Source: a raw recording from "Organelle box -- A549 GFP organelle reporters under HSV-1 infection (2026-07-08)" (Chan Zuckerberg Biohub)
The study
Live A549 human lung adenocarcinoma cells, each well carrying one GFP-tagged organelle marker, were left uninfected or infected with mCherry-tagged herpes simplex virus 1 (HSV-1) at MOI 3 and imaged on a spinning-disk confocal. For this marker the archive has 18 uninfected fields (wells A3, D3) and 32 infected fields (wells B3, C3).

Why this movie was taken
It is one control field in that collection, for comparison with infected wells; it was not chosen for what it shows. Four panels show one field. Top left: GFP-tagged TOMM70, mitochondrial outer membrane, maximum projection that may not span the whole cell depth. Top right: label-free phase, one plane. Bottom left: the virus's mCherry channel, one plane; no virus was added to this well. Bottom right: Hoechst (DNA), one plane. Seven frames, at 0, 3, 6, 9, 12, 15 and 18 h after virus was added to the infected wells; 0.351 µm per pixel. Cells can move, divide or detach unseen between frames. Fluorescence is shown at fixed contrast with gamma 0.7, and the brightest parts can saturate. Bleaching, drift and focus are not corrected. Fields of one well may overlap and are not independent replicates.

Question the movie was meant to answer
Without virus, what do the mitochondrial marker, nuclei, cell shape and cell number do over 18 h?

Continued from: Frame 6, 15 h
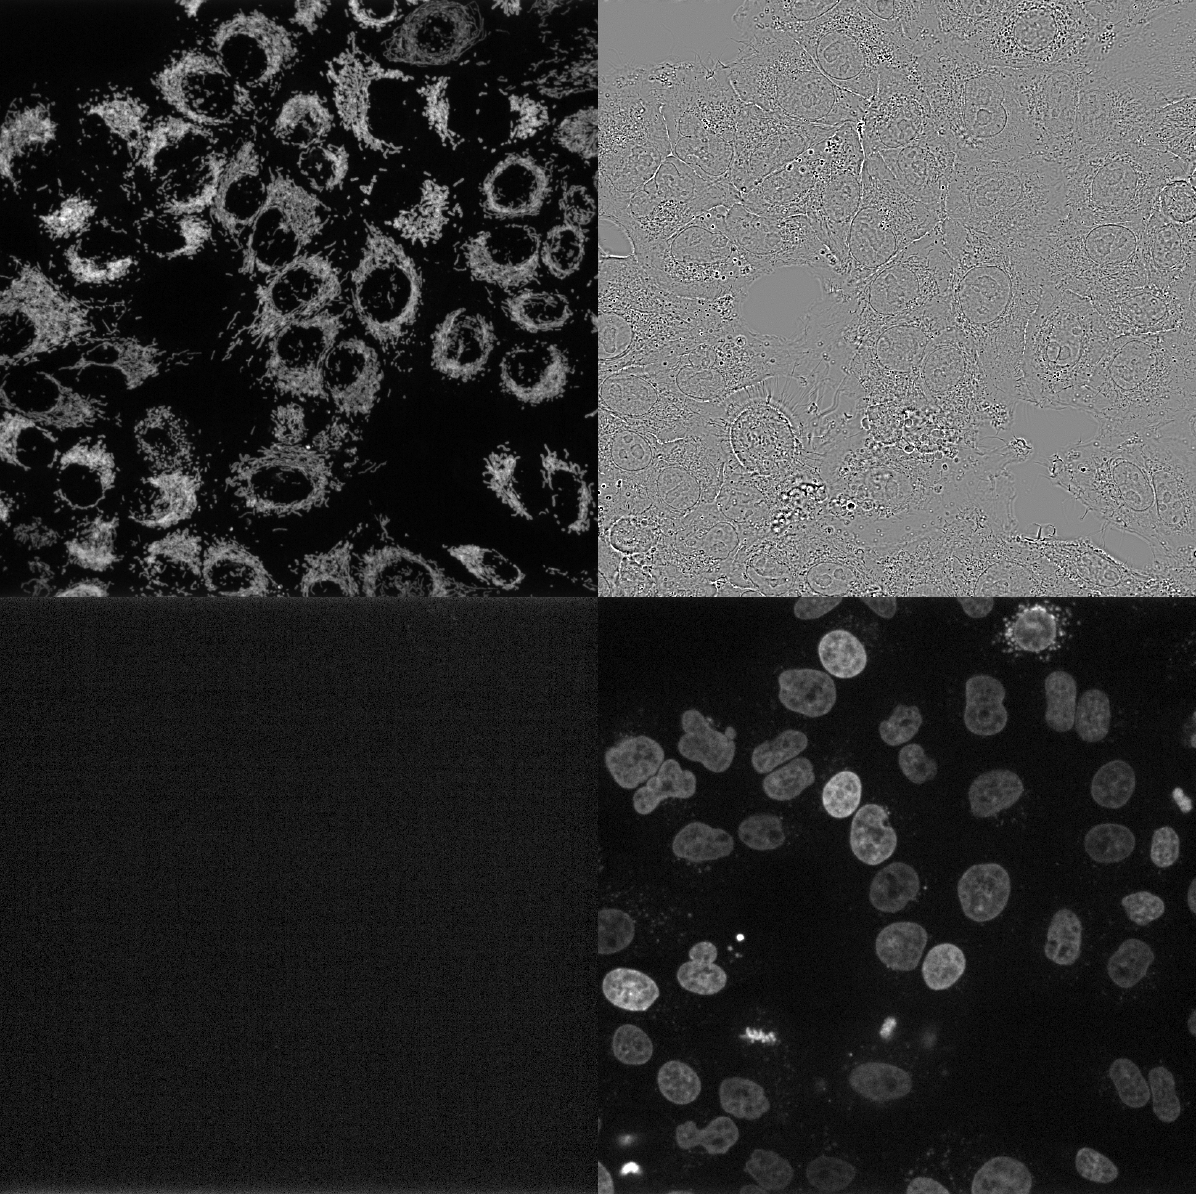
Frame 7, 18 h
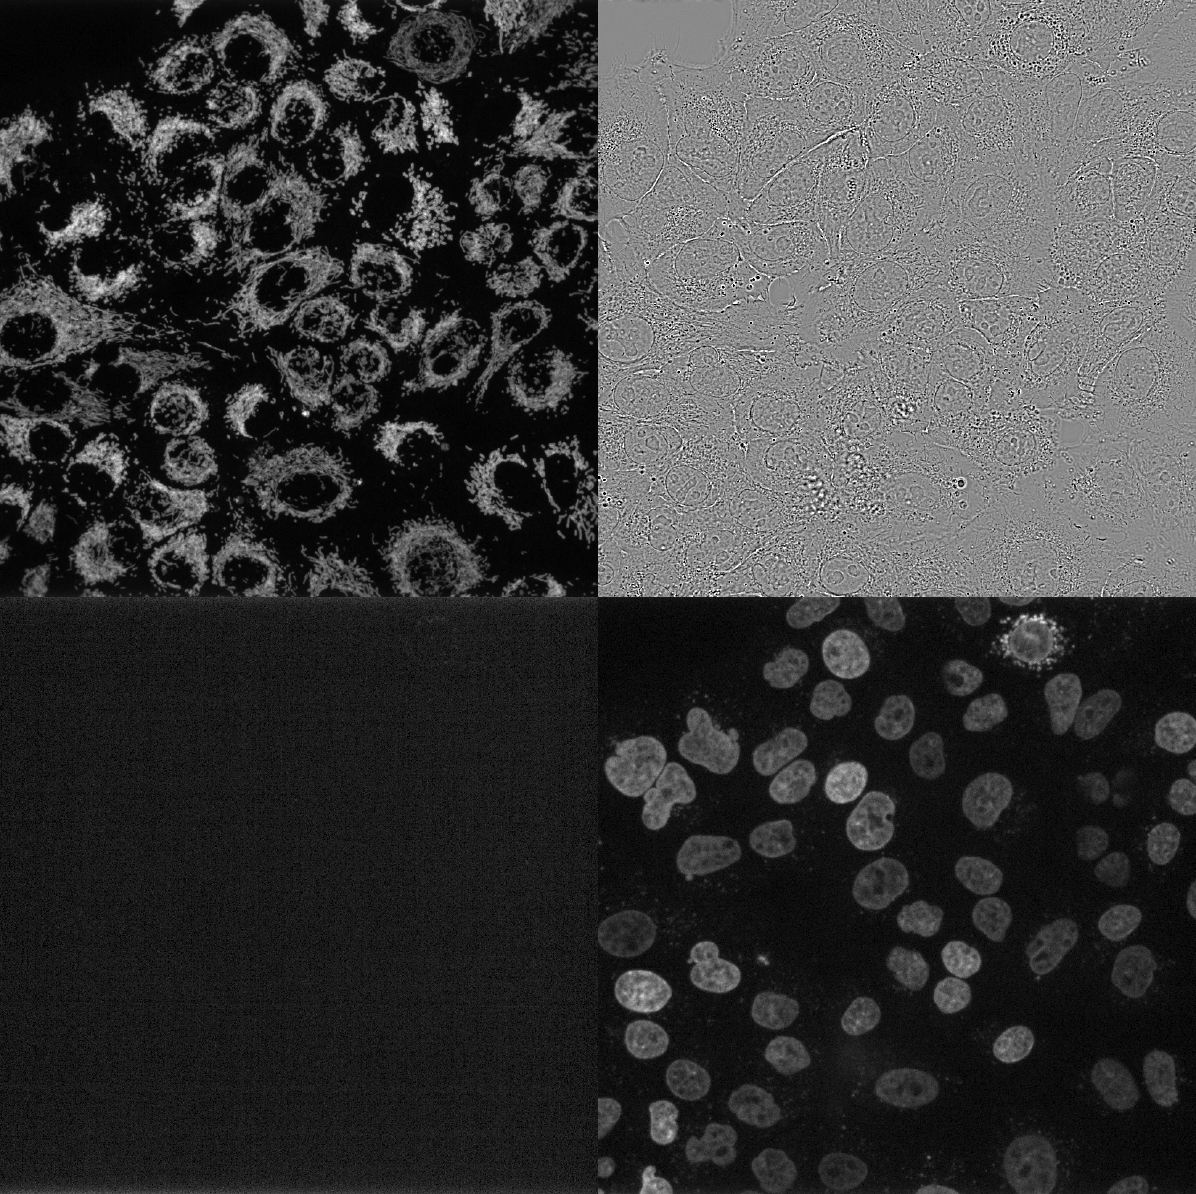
The wave of division at 15 h has run through to completion, and more cells have joined it. The lower-left metaphase cell is now two flattened daughters, each with a smooth nucleus ringed by TOMM70-labelled mitochondria. The cell in anaphase or telophase has probably separated into two daughters roughly 55 µm apart, with crescent-shaped mitochondrial clusters. At the lower-left edge, the paired chromatin masses have become two compact, bright, lobed nuclei, as expected soon after envelopes re-form. Pairs of smaller nuclei have also replaced single ones at about seven sites in the central, upper-central and right-hand islands. Those mitoses came and went unseen within 3 h, and no clear plate remains. The clustering in time may reflect partial synchrony or chance.

Many new daughters are compact, with mitochondria projecting over their nuclei, probably because they have not fully flattened. Spreading and added cells have nearly closed the gaps, leaving roughly 2% of the field bare.

The large cell right of the upper centre still has an intact nucleus, and its short mitochondria now look somewhat rounder, perhaps from local stress. Apoptotic vesicles persist, and the virus channel stays empty.

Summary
These A549 cells grew and moved without virus, remodelling their mitochondria as they divided, died or spread. At 0 h, TOMM70-GFP outlined mostly tubular, perinuclear networks, with parallel filaments in one spindle-shaped cell. That cell crawled forward by 3 h. By 6 h it had probably entered apoptosis, becoming a blebbed body with dotted mitochondria, and by 9 h it had broken into vesicles beside an apparently healthy neighbour.

Other cells kept cycling. Two had divided by 3 h and probably a third by 6 h. At 9 h, a rounded cell held by retraction fibres carried a condensed chromosome plate inside a ring of short mitochondria. By 12 h it had become two flattened daughters, each with perinuclear tubules, as expected if mitochondria are partitioned and then fuse again. Four cells were in mitosis at 15 h, and about seven further sites had gained small paired nuclei by 18 h. Two other uninfected fields show at most one mitotic figure each at 15 h, so this burst is probably local or chance. Spreading and added cells nearly closed the gaps, with bare substrate falling from roughly 30% to 2% of the field. Most divisions were inferred from before-and-after frames.

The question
The movie answers this partly. Without virus, most interphase cells keep tubular, perinuclear mitochondria. Shortening accompanies mitosis (9 and 15 h) and apoptosis (6 and 9 h), but is not confined to them: at least two large upper-right cells held short, thick mitochondria beside intact nuclei, one by 6 h (it divided by 12 h) and one clearly by 12 h. Most nuclei remain smooth or lobed, apart from mitotic figures and one probable death. Cells round up to divide, then flatten, and islands merge. Nuclei in view rise from roughly 40 at 0 h to roughly 65 at 18 h; division clearly contributes, but cells crossing the edges prevent a true growth rate. One field cannot establish normal variation, and TOMM70 does not report mitochondrial function.

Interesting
1. One upper-right cell keeps Hoechst-positive puncta around its nucleus from 0 to 18 h without visibly dividing. Faint virus-channel specks lie beside its nucleus in every frame and move with it, partly coinciding with the puncta by 18 h. Lysosomal dye or lipofuscin in a senescent-like cell is possible, and signal in two channels favours a broad autofluorescent material; cytoplasmic DNA is another explanation. The puncta are certain, their identity is not. Unstained spectra, LAMP1, anti-DNA and senescence staining would test this.

2. Three lobed nuclei in the upper-left island persist while cells elsewhere divide, and one keeps a small DNA body beside it from 0 to 18 h, like a micronucleus. Their combined outline grows roughly 1.7-fold, but several ordinary undivided nuclei grow by similar factors in this single plane, so growth alone does not mark them out. Earlier faulty mitosis, polyploidy or a long cell cycle could explain them. I am sure they persist, but unsure why. Lamin staining, DNA content and FUCCI tracking could distinguish these causes.

3. The large cell right of upper centre has short, thick mitochondria by 12 h that look rounder between 15 and 18 h around an intact nucleus. This could be reversible stress, fusion failure, early death or ordinary variation, since a similar neighbour went on to divide. I am sure they are short, but only weakly sure of the rounding. Longer imaging with TMRM, a caspase reporter and Drp1 inhibition would help.

